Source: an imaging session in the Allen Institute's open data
# Two groups of VIP cells in visual cortex: one follows arousal, the other the picture that has just gone

When a picture in a steady rhythm fails to appear, the VIP interneurons of mouse visual cortex become active. This is usually described as a general signal that says nothing about which picture is missing. In one small patch of cortex, in one mouse, that description fitted only some of the cells. Six of fifteen VIP cells responded about five times more strongly when one particular picture went missing than when the others did. They fired in the blank after that picture, and more so the longer it had been repeating. Six other cells, partly mixed in among them, cared little about the picture and followed the pupil.

The population also changed over the hour. It began the task almost silent, apart from a single cell, and its response to a missing picture grew more than fourfold. For most of that time the pupil gave no sign of it.

## The circuit and the experiment

VIP cells are inhibitory neurons named for a peptide they make, vasoactive intestinal peptide. Other work has shown that they mainly inhibit somatostatin (SST) interneurons, which inhibit pyramidal cells and also inhibit the VIP cells in return. Active VIP cells can therefore release pyramidal cells from inhibition. Running and arousal excite them, while high-contrast stimuli tend to suppress them (eLife 2020, PMC7591255).

The fifteen cells described here, one of which may be a touching pair, lay 175 µm deep in layer 2/3 of primary visual cortex, in a field of about 400 by 350 µm. They carried the calcium indicator GCaMP6f and were imaged 31 times a second. Activity is given as the percentage rise of fluorescence above its resting level, which includes a large background and so understates dim cells. "Inferred firing" is an estimate of spiking drawn from that signal.

The mouse, a four-month-old female, watched one of eight natural pictures flash for 250 ms every 750 ms, with grey in between. The same picture repeated for a while and then changed, and a lick at the change earned water. On 193 occasions a flash was left out. The mouse had seen these pictures in eleven earlier sessions but had met omissions in only one. Five minutes of grey screen came before and after the hour-long task, and a short film, shown ten times, ended the session.

She licked to 68% of 182 changes and to 36% of 25 sham changes, and often licked too early. She hardly ran, exceeding 5 cm/s for only 1.6% of the task. That stillness is useful, because it shows what VIP cells do when locomotion is not driving them all at once.

## 1. Familiar pictures hold the cells down, and blanks release them

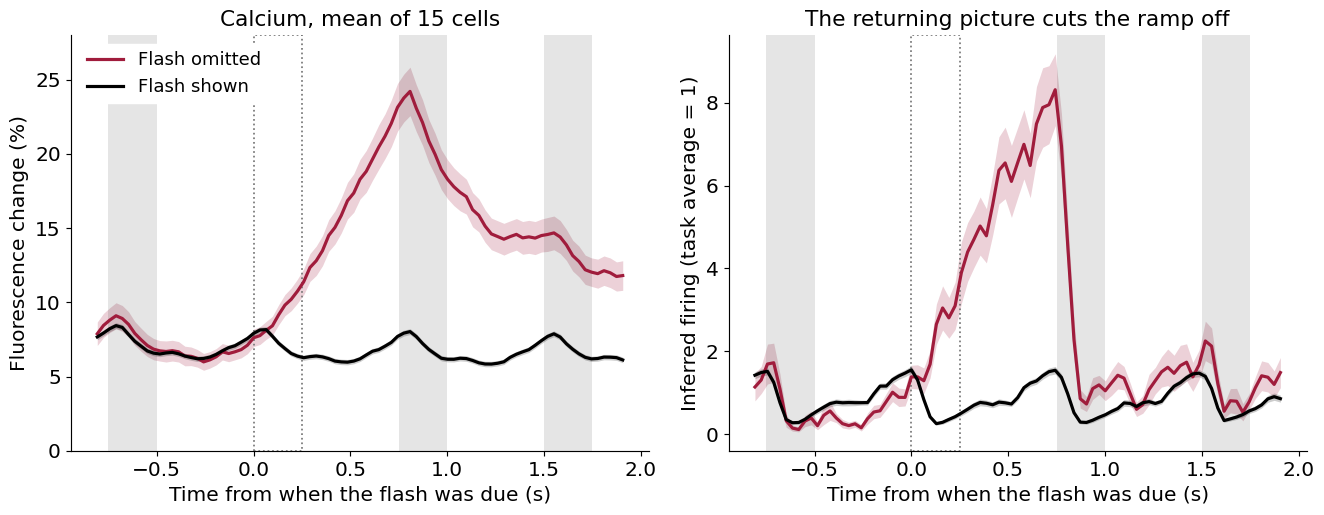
Grey bars mark pictures, the dotted box marks the flash that was either shown or omitted, and bands show standard errors. In the ordinary rhythm, inferred firing was three times higher at the end of each blank than during the picture. When a flash was omitted, firing kept climbing, to about six times its level at the end of an ordinary blank.

All fifteen cells took part. Their omission response, the rise from the time the flash was due to the time the next one arrived, averaged 14% and ranged from 3% to 62%. It remained in every cell after the glow of the surrounding tissue was fully subtracted. Omissions did not make the mouse run or move her eyes more often.

The cells rose at different speeds but stopped together. They reached half their peak between 0.29 and 0.58 s after the missing flash, in an order that was only moderately repeatable (rank correlations of 0.48 and 0.72 for two ways of dividing the trials). Fourteen of the fifteen peaked about 30 to 60 ms after the picture returned, give or take one imaging frame. Inferred firing then fell by 86% within the next few tenths of a second.

This ramp is the standard result for familiar pictures (Garrett and colleagues, eLife 2020, PMC7043888). Its likely cause is fast inhibition recruited by each picture, perhaps from SST cells, followed by slow recovery. Electrical recordings in the same task suggest that visual cortex simply continues to ramp through an omission, without marking the moment of the expected flash (Science Advances 2025, PMC12094227). One event here agrees. When the flashes stopped for good, with the mouse standing still, the population went on climbing for 3.4 s, reached 139% and took over a minute to subside. An ordinary omission seems to show only the start of a much longer release.

## 2. Neighbouring VIP cells form two groups

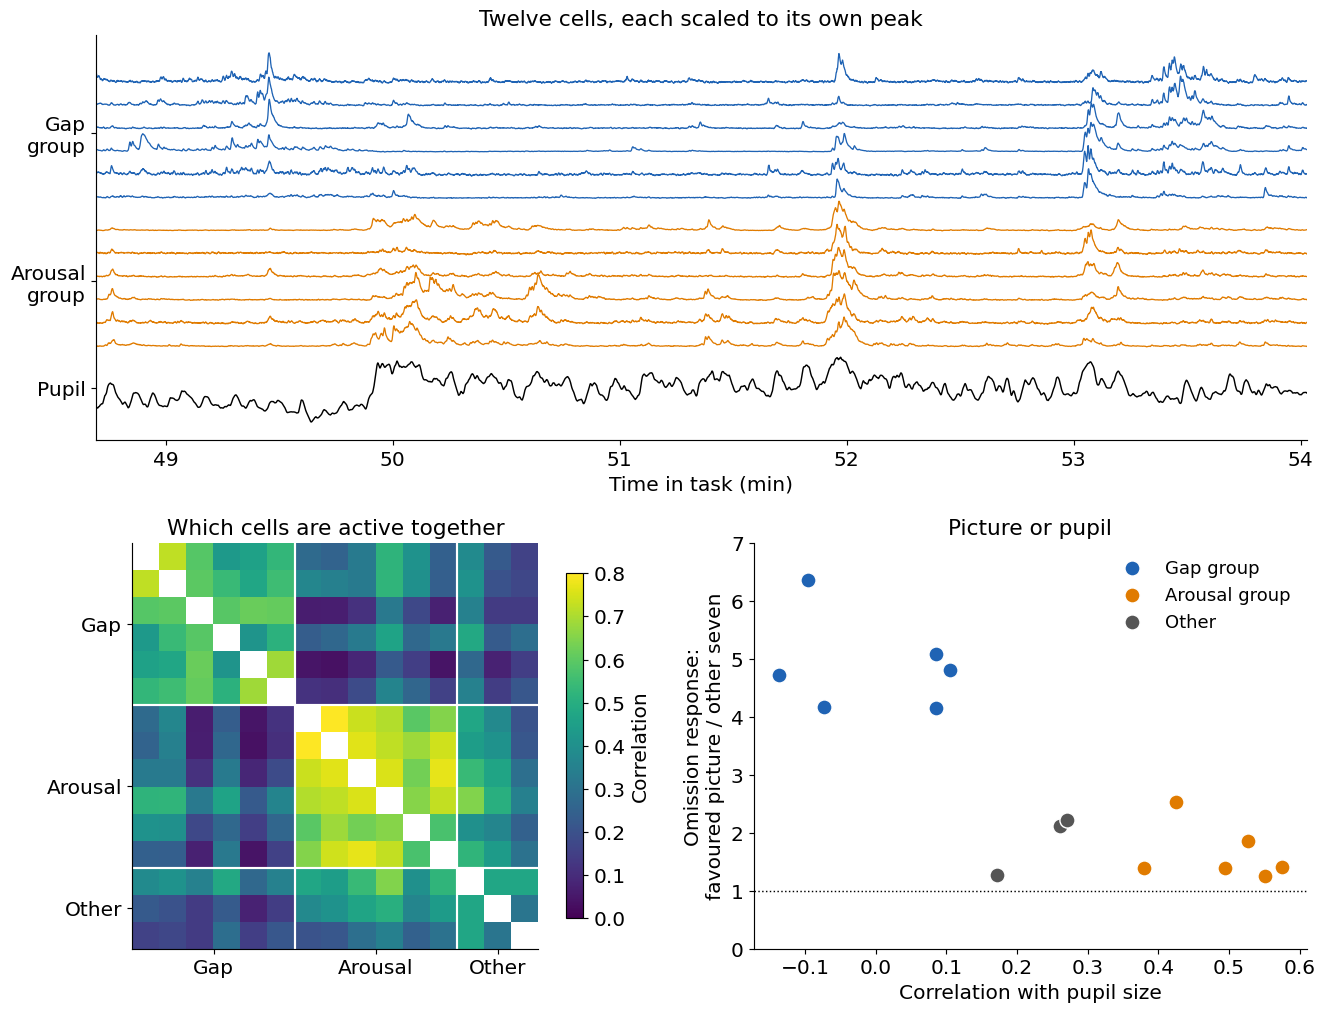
Twelve of the cells fell into two groups of six, called here the gap group and the arousal group. During the task, pairs of cells within the gap group correlated at 0.56 on average, and pairs within the arousal group at 0.70. Pairs drawn from different groups correlated at only 0.24. The remaining three cells fitted neither group as well.

The division was weaker outside the task that defined it. Of the 462 ways to split these twelve cells into two sixes, the same split was the best during the later grey screen, and again during the film, though the groups were less distinct. On the opening grey screen, when the gap cells were mostly quiet, only the arousal group held together.

The groups overlapped in space, although all six gap cells lay in one half of the field. Cells lay on average 148 and 171 µm apart within the two groups, and 166 µm apart between them.

During the task every arousal cell followed pupil diameter, with correlations from 0.38 to 0.57. No gap cell did (−0.14 to 0.10). The arousal group as a whole correlated with the pupil at 0.58, and still at 0.29 when the wheel was at rest. Its calcium led the pupil by roughly 0.2 s. Around 151 rapid eye movements, which tended to come with body movement, the arousal group rose by 7% while the gap group did not reliably change. Movement of the brain under the microscope explained almost nothing, correlating at 0.13 or less with any of the twelve cells.

Pupil and picture were not all that bound each group. With the effects of pupil, running, licking and picture identity removed, correlations were still 0.52 and 0.54 within groups, against 0.25 between them. The members of each group probably share inputs or are connected to each other.

Molecular subtypes of interneurons are known to differ in how they follow arousal, even within the VIP class. Across interneurons, the differences go with the acetylcholine receptors the cells express (Bugeon and colleagues, Nature 2022, PMC9279161). The two groups might be two such subtypes, but this is a guess, as the recording carries no subtype labels.

## 3. The gap group responds most when one particular picture has gone

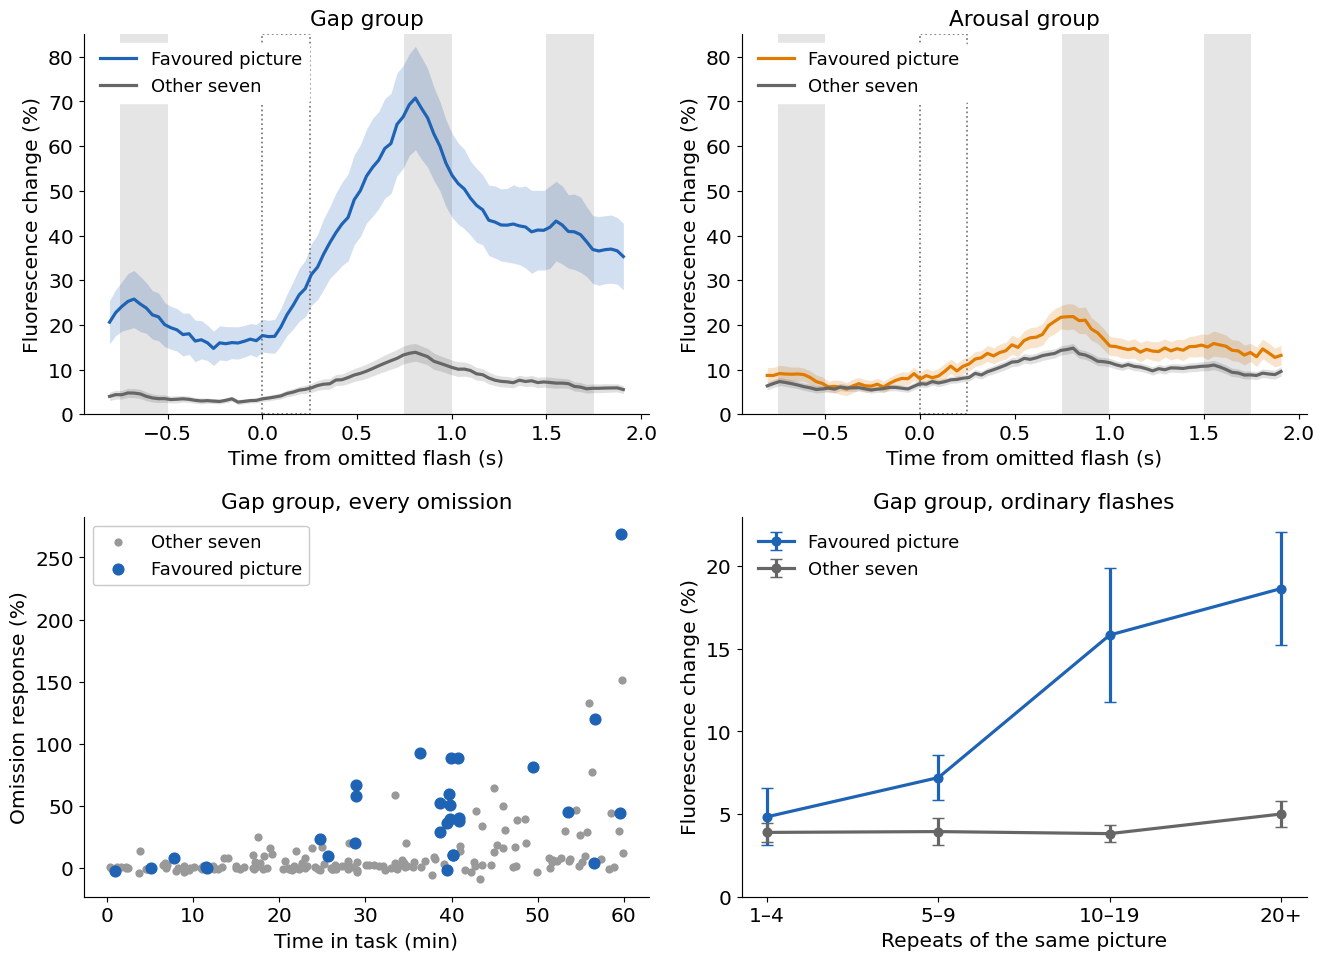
All six gap cells favoured the same picture. When it was omitted, the group rose by 46% (30 omissions, in 14 separate runs of that picture, or 49% without the one long run that held 11 of them). When one of the other seven was omitted, it rose by 9% (163 omissions), with averages for single pictures between 3.5% and 17%. In individual cells the ratio ranged from 4.2 to 6.4. Shuffling picture labels among runs from the same part of the session almost never produced so large a preference (p < 0.001), even with any of the eight pictures allowed to win.

The arousal group showed a much smaller difference, 12% against 7%, which was not reliable (p = 0.11). One of its members did share a weaker version of the preference, so the border between the groups is not absolute.

The screen is the same grey in every omission, so the difference must be a trace of what came before. Behaviour did not account for it. When the mouse was neither licking nor moving, the responses were 57% and 15%. Omissions of other pictures within five minutes of the favoured ones gave only 11%. Allowing for pupil, gaze, licking, running and brain motion barely altered the difference, from 33 to 31 percentage points.

The preference was fairly stable. Each of the six cells favoured the same picture in both the first and the second half-hour, although two cells switched favourite in one subset when alternate runs were compared. It was absent in the first twenty minutes, when the group was nearly silent and that picture was omitted only five times.

Earlier work on this task found that the VIP population carries no information about the preceding picture (as summarised in iScience 2025, PMC11787536). This patch is an exception, though its signal need not be a prediction of the missing picture. The picture before an omission is also the picture expected, so an after-effect and an expectation would look alike. The simpler guess is an after-effect, since the fivefold difference was already there before the flash went missing (20% against 4%). The six cells may share input from excitatory neurons that fire when this picture ends, or share inhibition that this picture leaves especially weak.

## 4. The preference builds as the picture repeats

The favoured picture did not excite the gap cells when it appeared. Their calcium did not rise on its first flash. During its later repeats they fired about five times more at the end of each blank than during the picture itself.

What grew with repetition was their overall activity across the cycle of flash and blank (lower right in the figure above). In the 15 runs of the favoured picture long enough to tell, the group averaged 3.7% over the first four repeats and 17% from the tenth repeat on, that is, after about 7.5 s. It rose in 14 of those 15 runs. With other pictures it rose only from 2.9% to 4.1%, a much smaller change (p = 0.003 for the difference). Recovery from drinking does not explain this, since the seven runs that began without a reward showed the same climb, from 3.9% to 17%.

These cells therefore reflect both which picture is being shown and how long it has been repeating. Their preferences among the eight pictures during ordinary flashes carried over from one half-hour to the next, with a median correlation of 0.77, against 0.31 in the arousal group.

During sustained visual stimulation, VIP cells are known to grow more active over seconds, while most SST cells adapt (Nature Communications 2022, PMC8873261). Picture-specific fatigue of the inhibition onto the gap cells would produce this build-up. It would also let them escape further during an omission. SST cells were not recorded, so that link remains a hypothesis.

## 5. The population wakes over the hour

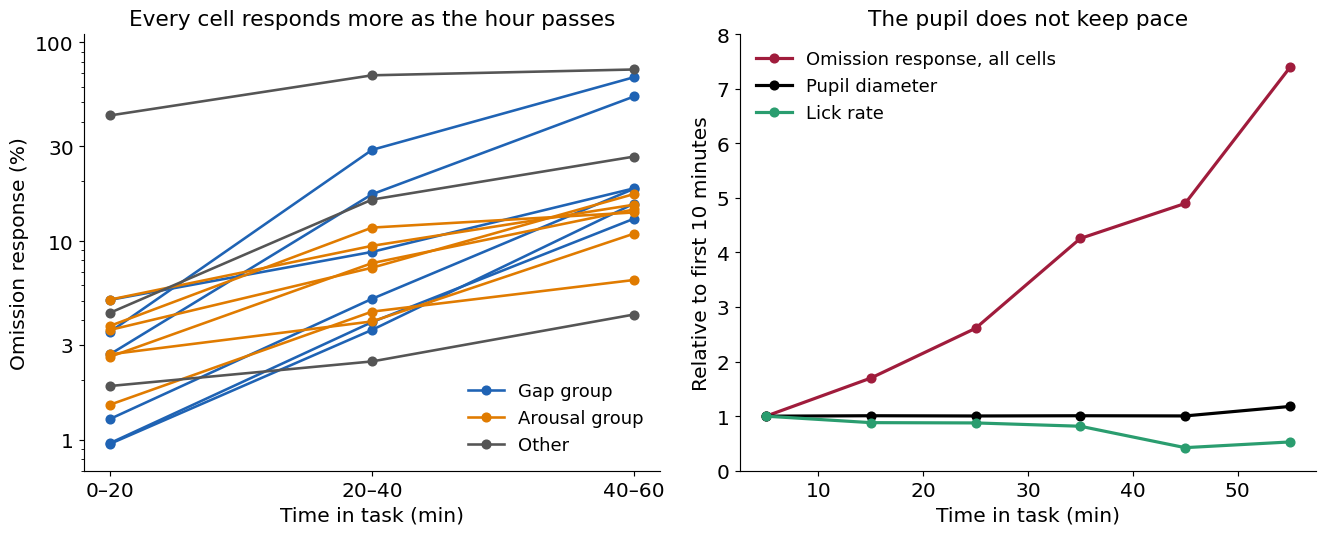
The mean omission response was 5.5% in the first twenty minutes, 13% in the second and 25% in the last. It grew in all fifteen cells. The gap group changed most, from 2.4% to 31%, while the arousal group went from 3.2% to 13%.

Early on, one bright cell that belonged to neither group dominated the signal. It responded with 43%, when no other cell averaged more than about 5%, and it supplied half of the summed response, or about a third with the background removed. By the end its share had more than halved. The number of cells rising by more than 20% on an average omission went from 0.9 to 4.6. The population gained strength largely by recruiting cells.

Arousal, as the pupil reports it, was not the cause. Mean pupil diameter stayed within 1% of its starting value for fifty minutes, during which the response grew fivefold. Only in the last ten minutes did the pupil widen, by 18%. The growth also appeared in omissions with no licking or movement (5.7% to 27%), and with the favoured picture left out (5.7% to 20%).

Drift of the tissue is a more serious rival. The field slid about 17 µm sideways, and the resting brightness of individual cells changed by factors of 0.6 to 1.9, which suggests a change of focus too. Yet the five cells that dimmed also responded more, going from 11% to 42%, and growth was not detectably related to the change in brightness. Nor were the cells invisible at first. Twelve produced transients above 50% on the opening grey screen, whereas only two did so in the first ten minutes of the task. Drift may distort the size of the growth, but it is unlikely to have created it.

The growth was not specific to surprise. The small ramp in ordinary blanks also more than tripled, and the arousal group's activity at equally wide pupils, away from omissions, rose from 5% to 20% over the first fifty minutes. One guess is that an hour of flashes gradually weakens the inhibition they recruit. Another is that thirst holds these cells down and fades as the mouse drinks. Her hit rate did fall, from 78% and 80% in the first two thirds to 51% in the last, but the response had more than doubled before that fall. One session cannot separate elapsed time, satiety and growing experience of omissions.

## 6. The arousal group rises late after reward, and neither group reliably predicts the choice

A detected change and its reward brought no quick burst in either group. The arousal group stayed flat for the first two seconds. It reached half its peak 2.4 s after the water arrived and peaked at about 4 s, some 7% above its earlier level. Missed changes brought no such rise.

The pupil widened by 10% after hits, and the cells rose more on trials when it widened more (correlation 0.46). But the pupil was halfway there within 0.5 s, so these cells, which usually led it, now trailed it by about two seconds. They rose at about the time the mouse stopped licking, typically 2.8 s after the water. Drinking, or the new picture, may briefly hold them down.

The gap group went the other way after hits, from 4.9% to 2.4%. It also fell after misses, so the new picture, which resets the build-up, may matter more than the water.

Reward has been reported to activate most VIP cells across the cortex during early learning, with slower responses in visual cortex (eLife 2022, PMC9683790). In this well-trained mouse, the rise was slow, was carried by part of the population, and could reflect arousal or the end of drinking rather than reward itself.

The gap group at first seems to foretell mistakes, averaging 14% before misses and 5% before hits. But misses and strong activity both came late in the session. Among trials close together in time, its activity separated misses from hits little better than chance (55%, where chance is 50%; p = 0.23). Omissions did affect the mouse. When not already licking, she licked to 48% of the flashes that followed one, against 17% of ordinary flashes. The size of the ramp did not predict which of them drew a lick.

## 7. Running during the film switches both groups on

After the task the mouse finally ran, for about 66 s on the grey screen and 43 s during the film. On grey, running lifted the arousal group to 117% and the gap group to 37%. That was well above their resting levels afterwards, 14% and 9%. But both groups had averaged about 50% at rest in the first minute after the flashes ended, so the gap group's share may partly be the tail of that release.

The film gave a clearer answer. While the mouse stood still, both groups were nearly silent, at 2% for the gap group and 5% for the arousal group. When she ran, they rose to 77% and 168%, with only one gap cell staying quiet. Because both switched on and off with each bout, cells of different groups correlated at 0.61 over the whole film, but at only 0.17 within the bouts. The content of the film mattered much less, as a typical cell's activity correlated at only 0.14 from one showing to the next. A handful of brief bursts during the task, which came with movement and a wide pupil, also engaged nearly every cell.

The gap cells can therefore be reached by arousal, though they seem to need a stronger push than their neighbours. This rests on a few bouts of running. It suggests that the two groups might be harder to tell apart in a mouse that often starts and stops.

## What this suggests about the circuit

In this patch of cortex, every VIP cell was held down by familiar pictures and recovered in their absence. What set the strength of that recovery differed between neighbours. During the task, arousal lifted one group, the recent history of one picture lifted the other, and a slow change over the hour lifted both.

If these cells inhibit SST cells as VIP cells usually do, the local pyramidal cells have two routes to disinhibition. One opens when the animal stirs. The other opens just before the next flash, after a particular scene has repeated for several seconds, and might help offset adaptation to that scene. That function is a guess. Fifteen cells in one mouse show that such an arrangement can exist, but not how common it is.

